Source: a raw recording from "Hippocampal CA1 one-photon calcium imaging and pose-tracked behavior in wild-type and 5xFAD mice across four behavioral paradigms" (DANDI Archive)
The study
The collection (201 sessions, 47 mice, open-field and contextual fear tasks) was made to ask how hippocampal CA1 cells represent place, movement, objects and context across days, genotypes and treatments (saline or the NMDA-receptor antagonist MK-801).

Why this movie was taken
It is one recording of many, not chosen for its content. Wild-type female F29, 11 months old, is freely moving in a round 98 cm open field on day 1 of 3, with no injection that day (metadata assign her to the MK-801 group, injected before day 2). Dorsal CA1 is filmed through a GRIN lens; neurons express GCaMP6s, brighter as calcium rises. Left: fluorescence, fixed contrast. Right: local dF/F above each pixel's 30th percentile, diffuse background removed, black 0 to white +25.5%; field-wide changes show only on the left. The 178 frames each average 10 camera frames (about 0.34 s apart), covering 59.43 s from 659 s into the session. Scored speed is 0-2 cm/s throughout, always in the centre zone; the animal is not shown. Pixels are 2.53 µm; no clock or scale bar. The video was motion-corrected by the authors, with lossy compression (blocky texture); bleaching was not corrected. Orientation may be rotated or mirrored.

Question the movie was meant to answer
Which spots in the field change in brightness during this minute, when, and where?

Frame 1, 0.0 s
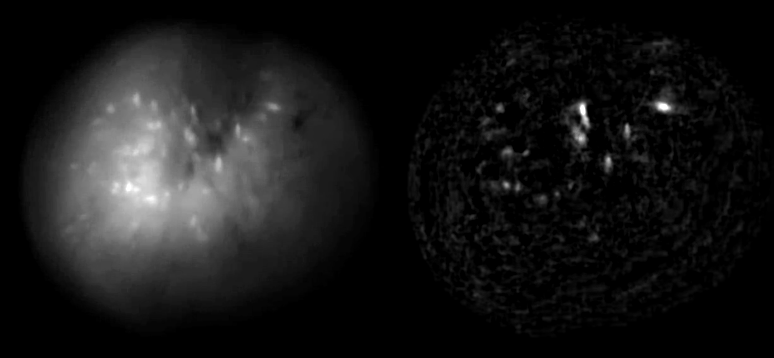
Dorsal CA1 in this wild-type mouse is sparsely active, with a handful of neurons holding raised calcium while most of the field stays near baseline. The cells are probably mostly pyramidal neurons. When such a neuron fires a burst, voltage-gated channels, helped by NMDA receptors at its synapses, admit calcium, which binds GCaMP6s. In other work this slow sensor brightens over a few hundred milliseconds and fades over a second or more, so each flash outlasts its spikes.

In a running mouse, many CA1 cells fire at particular places. This animal is nearly still in the arena centre, a state in which CA1 usually shows sharp-wave ripples, brief synchronous bursts, although a few cells can keep coding the resting location. The minute tests which cells fire, whether they repeat, and whether they fire together; no drug is on board.

Now the strongest dF/F comes from a narrow cell beside the dark, probably vascular gap, with a dimmer neighbour touching it, and from a lone cell across the gap. Two cells between them and several in the bright cluster are weakly raised. That cluster glows in raw fluorescence but adds little dF/F, so its brightness probably reflects expression, focus or resting calcium more than current firing. One frame cannot separate rising from decaying transients.

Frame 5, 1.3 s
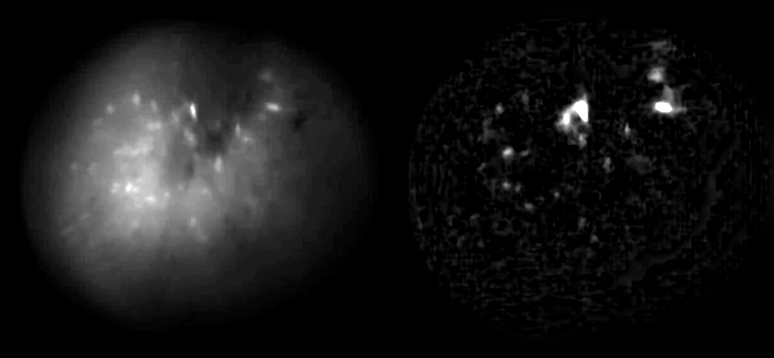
Several neurons on both sides of the dark gap fire within about half a second of one another, while others return toward rest. The narrow cell beside the gap was already raised, so this is new firing on top of residual calcium: its core clipped the dF/F display from the start, but its raw fluorescence contrast climbs about fourfold between 0.3 and 1.3 s, most of it between 0.7 and 1.0 s. A separate neighbour joins from 0.7 s, and the lone cell across the gap strengthens between 0.7 and 1.3 s, as a previously quiet cell above it switches on. One cell in the bright cluster also rises modestly.

The two cells between these groups fade, so their earlier signal was probably the tail of a past burst. The opposite directions argue against a field-wide focus or brightness change. The staggered onsets and continued rises suggest repeated spiking, perhaps over several ripples, rather than one shared ripple of roughly 0.1 s, but frame averaging and the slow sensor prevent ordering the spikes.

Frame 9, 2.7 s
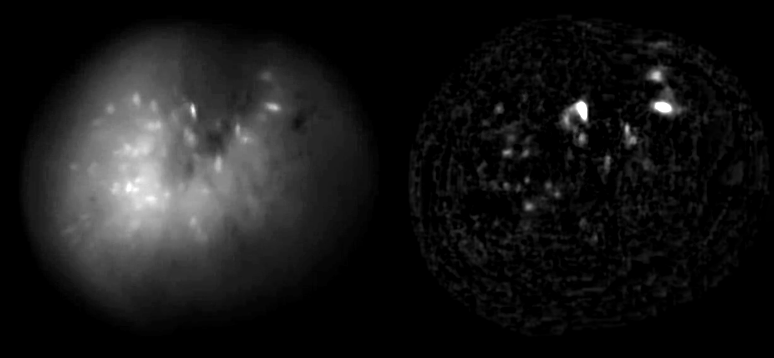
The first group of firing neurons is now splitting into cells that hold their calcium and cells that recover, while a weaker second set joins. The neighbour of the narrow cell loses about half of its GCaMP6s signal between 1.7 and 2.7 s, the slow decline expected once spiking stops, as pumps and exchangers clear calcium and the sensor releases it. That separate time course supports two cells rather than scattered light from one.

The narrow cell still saturates the dF/F display, but its raw fluorescence contrast has already slipped by about a fifth since 1.3 s, so clearance is under way behind the clipping. The lone cell across the gap instead holds almost level, so further spikes may be sustaining it.

Between them, a small narrow cell climbs gradually from 2.0 s, and a spot touching it appears by 2.7 s. In the bright cluster, the cell that rose at 1 s fades steadily as a few neighbours rise weakly, the lowest of them at 2.7 s. These late, scattered rises could reflect a ripple recruiting a different subset, but without an electrical recording that is a guess.

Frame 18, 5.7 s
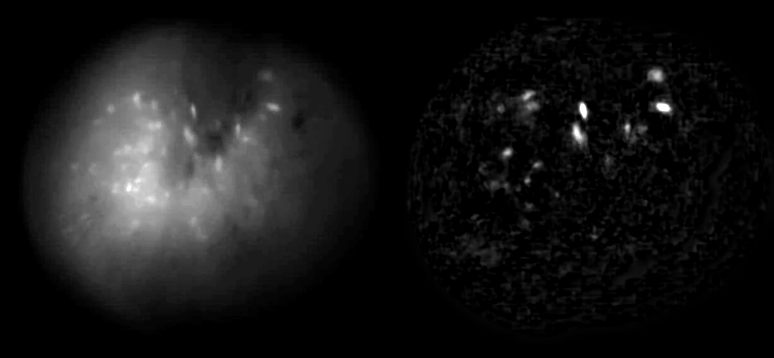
CA1 activity is passing to new cells as the first group winds down. Between 5.4 and 5.7 s, a neuron just below the narrow cell brightens sharply, in raw fluorescence as well, a rise within one averaged frame that fits a fresh burst. It overlaps a weakly raised spot but sits slightly to one side, so it is probably a different cell. At the upper edge of the bright cluster, two adjoining spots come up in turn, one by 5.0 s and the other at 5.7 s with the new burst, perhaps drawn in by the same network event.

Other cells fired earlier and alone: one cluster cell flashes at 4.7 s and is already fading by 5.4 s, while the small narrow cell across the gap peaks at 5.4 s as the spot touching it weakens.

The original narrow cell and the lone cell still clip the display, but both lose raw fluorescence. The narrow cell has dropped to less than half of its peak contrast, a half-time of roughly 3.4 s, while the lone cell declines far more slowly. Both are therefore recovering, the lone cell slowly enough that occasional spikes may be prolonging its calcium.

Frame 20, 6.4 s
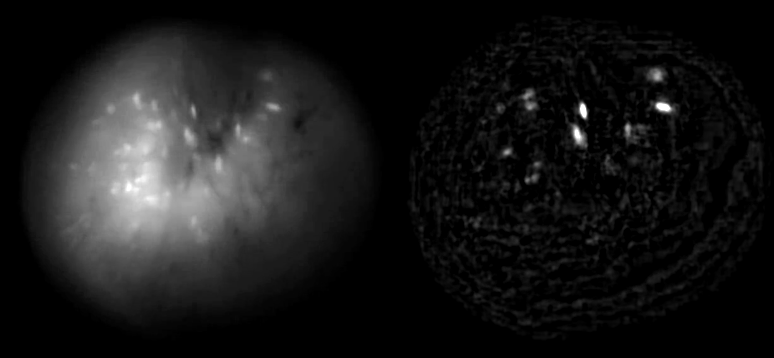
CA1 activity now rests mainly on the newest recruit, the neuron just below the narrow cell. Its GCaMP6s signal adds a little more at 6.0 s, holds there to 6.4 s, and its clipped area is already shrinking by then. A rise complete within about 0.7 s, followed by a plateau, fits one burst with slow sensor binding, so a second burst is not needed to explain it.

The narrow cell keeps recovering behind the clipped display, its raw fluorescence contrast falling by about a fifth between 5.7 and 6.4 s, as expected if calcium is being cleared without much new firing. The lone cell across the gap declines much less, so sparse spikes or a larger calcium load may be holding it up. The cell above the lone one dims slightly, and a cell at the edge of the bright cluster fades, as expected once spiking stops and calcium is cleared.

Texture changes across the whole field at 6.4 s, probably from compression, so brightness shifts among the weak cluster spots there are not safe evidence of firing.

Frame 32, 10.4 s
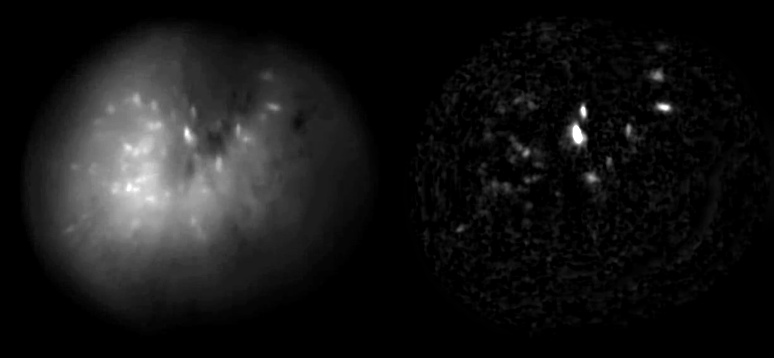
The recruit below the narrow cell recovers and then fires again, so this CA1 neuron is bursting repeatedly in a nearly still animal. Its GCaMP6s signal falls from 6.4 to 9.1 s as calcium is cleared. Between 9.1 and 9.7 s it jumps past its earlier level, brightens in raw fluorescence too, and is still clipped at 10.4 s. As it faded, two touching parts became visible, and the renewed rise centres on the upper one, supporting my view that a separate cell lies beside it.

The narrow cell and the lone cell across the gap keep shrinking gradually and show no matching jump, so the new burst is not shared by every recently active cell. The adjoining pair at the cluster's edge fades as well.

By 10.4 s a previously quiet spot below the refiring neuron switches on, and one cluster cell rises weakly. Their later onset could reflect another ripple or independent firing; the movie cannot distinguish these.

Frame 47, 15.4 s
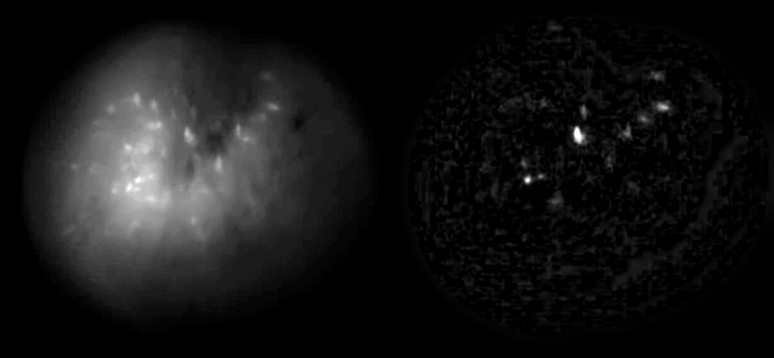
CA1 activity shifts into the bright cluster, where two adjacent spots, probably separate neurons, fire twice. Both rise at 11.4-11.8 s, fade by 12.8 s, then return more strongly at 13.8 s, the brighter one reaching the display ceiling and staying high at 15.4 s while its partner fades. Their paired rises suggest shared input, though a cell and its own process, or scattered light, could look similar.

Across the gap, a source just below the small narrow cell jumps at 13.8 s and then fades; the small narrow cell itself barely changes, so a neighbour probably fired. This near-coincidence fits one network event, possibly a ripple, recruiting cells on both sides. A spot beside the lone cell rises separately at 11.8 s, fades, and returns weakly at 15.1-15.4 s.

The refiring neuron recovers slowly but still clips, while the spot below it has nearly gone by 13.8 s. The original narrow cell falls well below the ceiling and the lone cell dims, with no fresh jumps, so calcium clearance now probably outweighs any remaining spiking.

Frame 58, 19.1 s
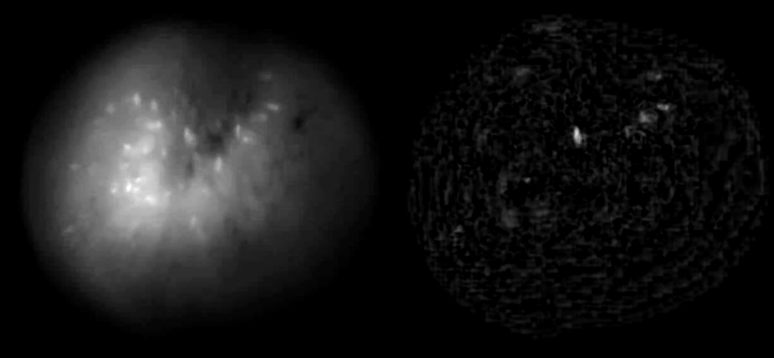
CA1 is quieting overall: calcium clearance dominates in the earlier cells while small, separate bursts still break through. The refiring neuron below the narrow cell shrinks steadily and drops below the display ceiling by 19.1 s, about 9 s after its jump; in raw fluorescence its contrast takes about 5 s to halve. That is slower than an isolated GCaMP6s transient usually decays in other work, so a large calcium load or sparse further spikes probably prolonged it. The original narrow cell is now close to baseline.

In the bright cluster, the stronger cell fades, but by 17.5 s a spot on its other side lights up to nearly match it, probably another neuron, and both decline by 18.5 s. Across the gap, the spot beside the lone cell dips, recovers at 17.5 s and strengthens at 18.5 s, with no jump in the lone cell itself. These staggered rises argue against one event driving both groups.

A faint, broad patch below the gap, perhaps an out-of-focus cell, comes and goes around 15.8-16.8 s. Hazy patches above and low in the cluster are already present at 18.8 s, before the field-wide texture change at 19.1 s, so weak out-of-focus firing is possible there but unproven.

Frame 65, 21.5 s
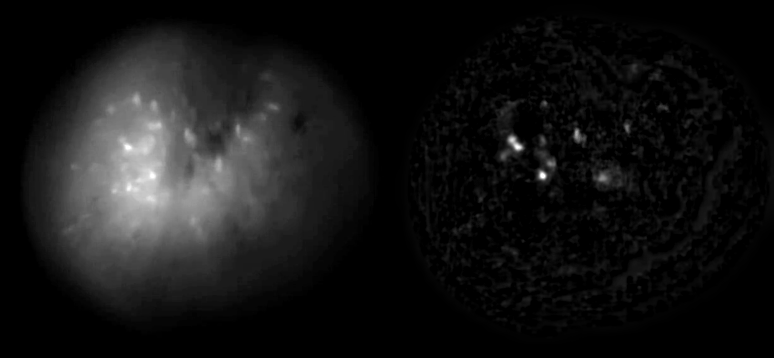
CA1 switches from scattered single-cell firing to a near-simultaneous burst in the bright cluster. Two separated sites there, an elongated pair of touching spots and a compact spot with dimmer neighbours, are barely raised at 20.8 s. Both jump by 21.2 s and reach or approach the display ceiling at 21.5 s, brightening in raw fluorescence too. The compact spot lies within a few micrometres of the dimmer member of the pair that fired at 11-15 s, so that cell has probably fired again, this time without its partner. Shared excitatory drive could align these onsets, and a ripple is one candidate; synchronous CA1 firing at rest also occurs outside ripples (PMC12517686). With only a few sites involved, independent bursts could also coincide by chance.

A broad patch below the gap joins only at 21.5 s, probably a deeper, out-of-focus cell or overlapping processes.

Before this, what is probably the small narrow cell across the gap fires alone, rising from 19.5 s, peaking near 19.8-20.1 s and mostly recovering by 21.5 s, as expected for a brief burst. The lone cell's group fades, and the refiring neuron keeps recovering without joining the cluster event, so recruitment is selective.

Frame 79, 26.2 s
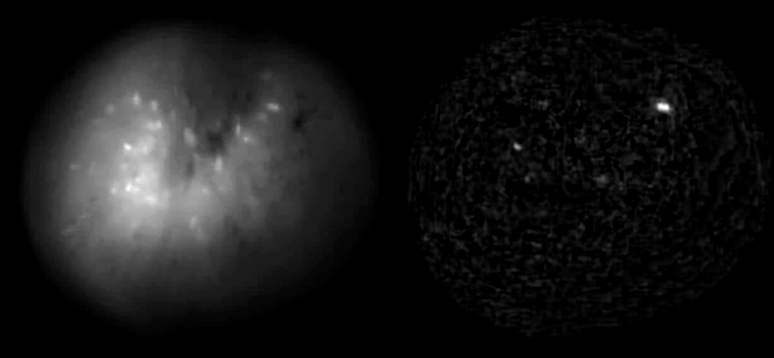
The cluster burst subsides, and a strong, separate burst then breaks out across the gap. Between 23.5 and 23.8 s, the GCaMP6s signal at the previously fading lone-cell site jumps to the dF/F ceiling and brightens in raw fluorescence. The new signal is centred within about 2 µm of the first one, so the lone cell itself has probably fired again, though less strongly than at 1 s. The signal still clips at 26.2 s with only modest shrinkage, so a large calcium load or further spikes could be sustaining it. No comparable jump occurs in the cluster, so this burst does not continue that group event.

The cluster's neurons recover at different rates. In the elongated pair, the upper spot fades faster while its partner lingers to 26.2 s, supporting two cells. The compact spot declines, but at 22.5 s the brighter member of the pair from 11-15 s fires again beside it, more than a second after its former partner, so the two do not always fire together.

The broad patch below the gap fades until 24.2 s and then brightens again at 24.5-24.8 s, a second bout of firing in an out-of-focus source, before dimming by 26.2 s. The refiring neuron approaches baseline.

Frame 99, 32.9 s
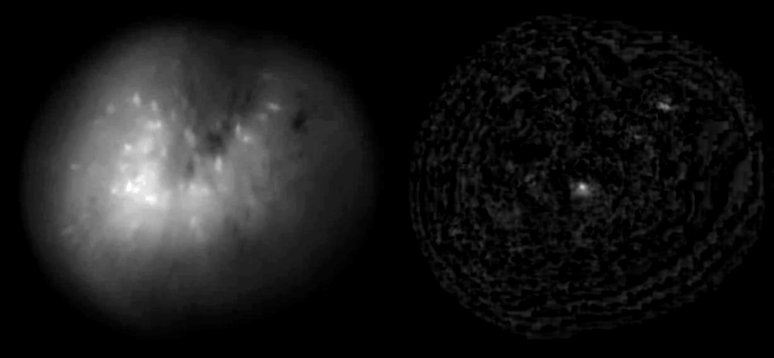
CA1 returns to brief bursts scattered across the field, the strongest now just below the dark gap. A narrow source there rises by 28.5 s, dips slightly and stays raised to 30.6 s. At 30.9 s a second GCaMP6s signal jumps beside it, rounder, haloed and centred slightly to one side, and peaks at the display ceiling by 31.2-31.6 s, with a matching rise in raw fluorescence. A second, overlapping and perhaps deeper cell probably fired rather than the first refiring alone. Its signal falls from 31.9 s, as expected if spiking has stopped.

One bright-cluster cell rises at 27.9 s, slightly before that first source, possibly through shared input, but it fades faster. Neighbours rise weakly at 30.6 s and are indistinct by 32.9 s. A thin structure at the cluster's far edge is brightest near 26.9 s, and a broad, probably out-of-focus source above the gap at 29.5 s, so recruitment is staggered.

The lone-cell site declines steadily, favouring slow calcium clearance over renewed strong bursts. A spot touching it is raised at 29.9-30.9 s, probably a neighbour firing briefly.

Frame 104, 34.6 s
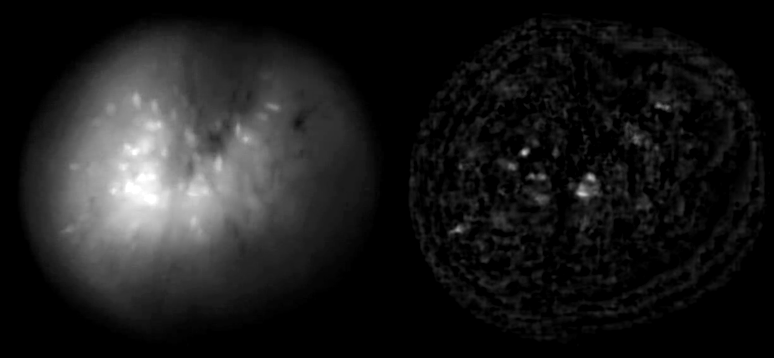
CA1 produces a second group of near-coincident bursts, this time in cells below the dark gap and across the bright cluster. At 33.2 s, two sources appear against the haloed one below the gap, one beneath it and one on its upper side, while two touching cluster spots begin to rise. The one beneath sits where the narrow source of 28.5 s did, so that cell has probably fired again. By 33.6 s these are stronger, and two further cluster sites and the thin structure at the far edge have joined. Such clustered onsets, within about 0.7 s, could reflect shared excitatory drive, perhaps one or more ripples, although independent bursts could also fall this close together. The lone-cell site shows no matching jump, so recruitment is again selective.

The sources below the gap then dim by 34.6 s as calcium clearance begins to outweigh new entry. The upper cluster cell peaks near 33.9-34.2 s and then declines, while a broader spot lower in the cluster strengthens only from 33.9-34.2 s, perhaps a late-recruited or deeper cell. Raw fluorescence also climbs over the whole field from 33.9 s, to about a fifth above its usual level by 34.6 s. Diffuse calcium in out-of-focus processes could contribute, but blood-volume or illumination changes could look the same, so faint patches across the gap are unsafe evidence of firing.

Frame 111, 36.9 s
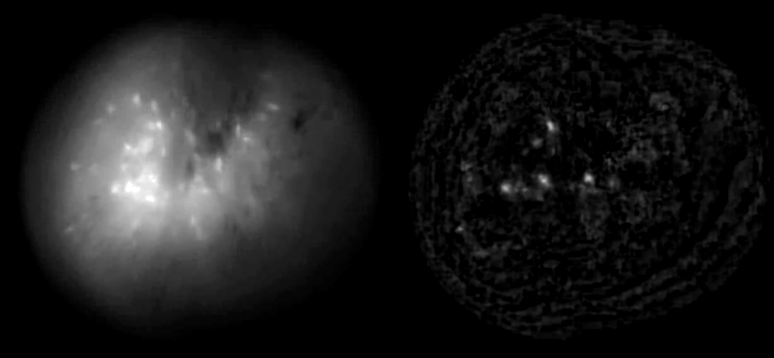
CA1 activity turns over again: the burst group of 33 s fades, and different cells fire one after another. Most of the cluster cells from that group sink toward baseline by 35.3 s. Below the gap, the source on the upper side of the haloed cell instead strengthens from 35.3 to 35.9 s while the lower source keeps fading. These opposite courses support two cells, the upper one probably spiking again before its calcium starts to clear.

A neuron at the cluster's upper edge begins to rise at 35.6 s, peaks in dF/F and raw fluorescence at 35.9 s, then dims. Two lower cluster sites follow: the elongated one nearer the gap jumps at 36.6 s and eases by 36.9 s, as the compact one farther away strengthens. Neither shape sits where its look-alike fired at 21 s, so they are probably different cells and not a returning group. The overall spread, about a second, suggests successive inputs rather than one brief ripple.

Raw fluorescence across the field stays raised, peaking about a quarter above its usual level at 34.9 s, and drops back at 36.9 s. This slow change is too broad and long to be one cell's burst; its source cannot be told here, and the single-cell jumps within it are too sharp and separately timed to be caused by it.

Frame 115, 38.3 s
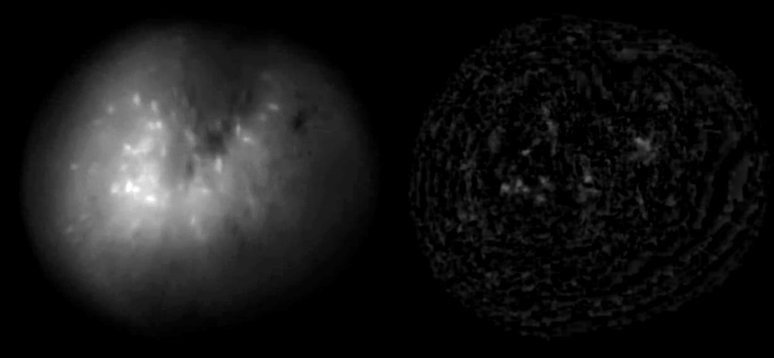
CA1 quiets as calcium clearance dominates in the cells that fired over the preceding seconds, with only one small burst standing out. The compact and elongated cluster sites fade together from 36.9 to 38.3 s, as does the source below the gap, so their last strong firing has probably ended. The neuron at the cluster's upper edge dims more slowly at first, then nearly vanishes at 38.3 s. That last drop coincides with a texture change, so its apparent speed is not a safe measure of recovery.

Between these sites, a small spot barely visible at 36.9 s rises to a peak at 37.6-37.9 s while the dim spot touching it fades. It sits exactly where the upper cluster cell peaked near 34 s, so that cell has probably fired again, more weakly and without the companions it had then. Weak spots between the compact and elongated sites hold up as those fade, perhaps from low-rate firing. A broad patch across the gap stands out at 38.3 s, but it arrives with the texture change, so firing there is unproven.

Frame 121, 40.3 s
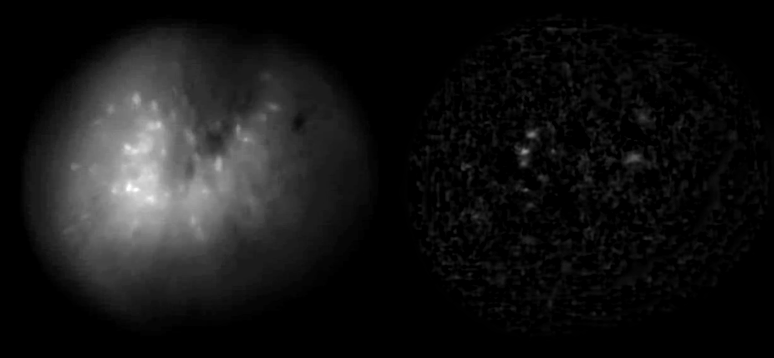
CA1 resumes scattered firing in the upper part of the bright cluster as the lower cluster cells keep clearing calcium. A spot there near the gap, weak at 38.6-38.9 s, fades while its neighbour farther from the gap climbs from 39.3 s, peaks at 39.6 s and dims gradually. Just below that neighbour, the cell that fired near 34 s and again at 37.6 s sinks into the background by 39.3-39.6 s. It reappears at 40.0 s with a touching partner, and both are brighter at 40.3 s, so this one neuron is bursting every few seconds. These steps of a few hundred milliseconds fit successive bursts in neighbouring cells better than one shared ripple, though slow sensor binding blurs the spike order.

Across the gap, a broad source strengthens at 39.3-40.0 s and eases by 40.3 s. It is centred lower than the doubtful 38.3 s patch and outlasts the texture change, so a different, probably out-of-focus cell likely fired.

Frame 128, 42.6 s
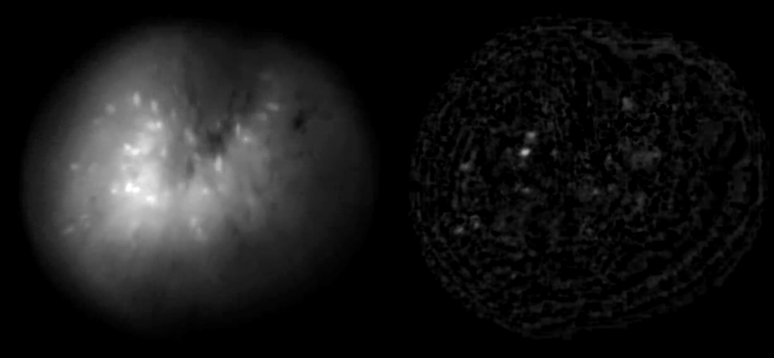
CA1 activity passes between two neighbouring sites in the upper part of the bright cluster, probably separate neurons firing in turn. The upper one, which had been dimming since 39.6 s, jumps in GCaMP6s signal between 40.3 and 40.6 s. It stays bright at 41.0 s, so it probably fired a second burst, then declines as calcium is cleared. The touching pair below it dims meanwhile, but the pair's upper member climbs again from 41.6 s and overtakes its neighbour by 42.0-42.3 s. This crossover rules out a common brightness change and fits successive recruitment, perhaps by separate inputs.

Across the gap, the broad source and a smaller spot above it strengthen around 40.6-41.0 s and largely fade by 42.0 s. Their near-coincidence with the upper site's burst could reflect one ripple reaching both sides, though the broad source was already active.

At 42.6 s texture changes field-wide and the cluster's diffuse glow brightens, so faint new patches at its far edge and across the gap are not safe evidence of firing.

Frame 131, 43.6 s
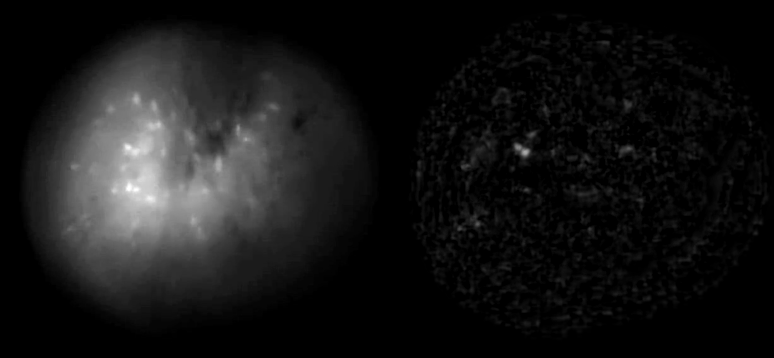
Firing in the upper part of the bright cluster spreads to one more cell. The spot that led at 42.6 s dims at 43.0 s, then recovers at 43.3 s as a touching site farther from the gap brightens to match it. That site coincides with the lower spot of the elongated pair in the 21 s burst, so the same neuron is probably active again, now with a different neighbour. Both hold their GCaMP6s signal at 43.6 s, and the added site also stands out more in raw fluorescence at 43.3 s, so two neighbouring neurons probably burst close together. Shared input would explain this, though part of the 43.0 s dip may come from the texture change at that frame. The upper site sinks to a faint streak, consistent with calcium clearance after its 40-41 s firing.

Across the gap, a compact source emerges at 43.0 s, above the broad one that is losing definition. It persists at 43.3 s and weakens by 43.6 s, probably a different cell's brief burst. Its slightly earlier appearance could still fit a common network event.

Weak signal at the cluster's far edge outlasts the texture change, making low-level activity there more plausible than at 42.6 s.

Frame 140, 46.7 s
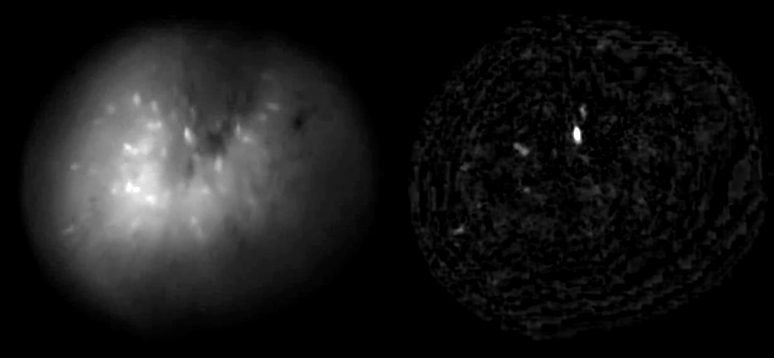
CA1 produces another strong burst, centred on the refiring neuron just below the original narrow cell, which fires again after some 20 s near baseline. At rest at 43.6 s, its GCaMP6s signal jumps at 44.0 s, saturates the dF/F display by 44.3 s and brightens in raw fluorescence. The original narrow cell above it, silent since its slow recovery ended near 19 s, follows: it is weak at 44.3 s, peaks at 44.7 s and has largely faded by 46.7 s. The two cells, some 55-60 µm apart, fired at separate times in the first ten seconds, so their near-coincidence now suggests a shared input rather than a fixed link. The refiring neuron still clips, but its saturated area shrinks, so calcium clearance probably now outweighs new entry.

Broad sources on the cluster's outer side and at the field's upper edge also stand out at 44.0-45.0 s and fade by 46.3 s. These are probably out-of-focus cells, the upper one at the place that brightened at 29.5 s, and one network event, perhaps ripples, could have recruited them. The cluster pair dims, then rebounds at 45.0 s, suggesting further spikes. The thin structure at the cluster's far edge rises at 46.0 s in raw fluorescence too, just before a texture change at 46.3 s, so brief activity there is likely.

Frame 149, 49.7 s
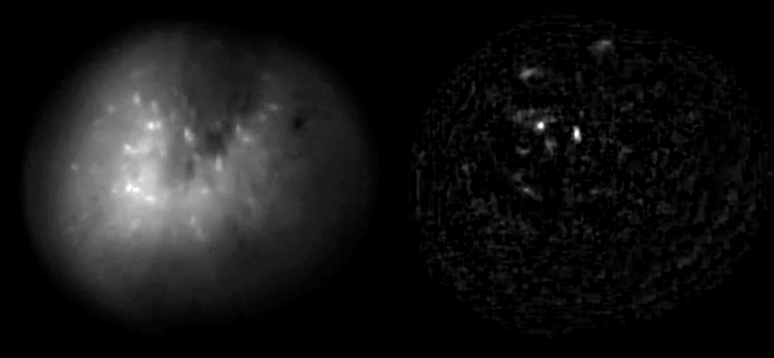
CA1 firing moves up through the bright cluster, cell by cell, and then widens into a looser group event. The member of the cluster pair nearer the gap, the neuron that has been bursting every few seconds since 34 s, jumps again between 46.7 and 47.0 s, is still bright at 47.7 s and fades by 48.3 s, when a neuron above it has switched on. That neuron's GCaMP6s signal rises from baseline within one averaged frame and peaks at 48.7 s, with a matching rise in raw fluorescence, then shrinks as calcium is cleared. The staggered onsets suggest successive inputs rather than one ripple.

As the upper neuron nears its peak, a broad source at the field's upper edge appears at 48.3 s and another above the cluster at 48.7-49.0 s; the first weakens by 49.7 s and the second only eases. These are probably out-of-focus cells, and a short run of ripples could have recruited them. The upper-edge source coincides with the one active at 44-45 s, so it is probably firing again.

The refiring neuron below the narrow cell shrinks steadily without a new jump, consistent with slow clearance. Haze around the upper neuron at 49.7 s arrives with a field-wide texture change, so firing there is unproven.

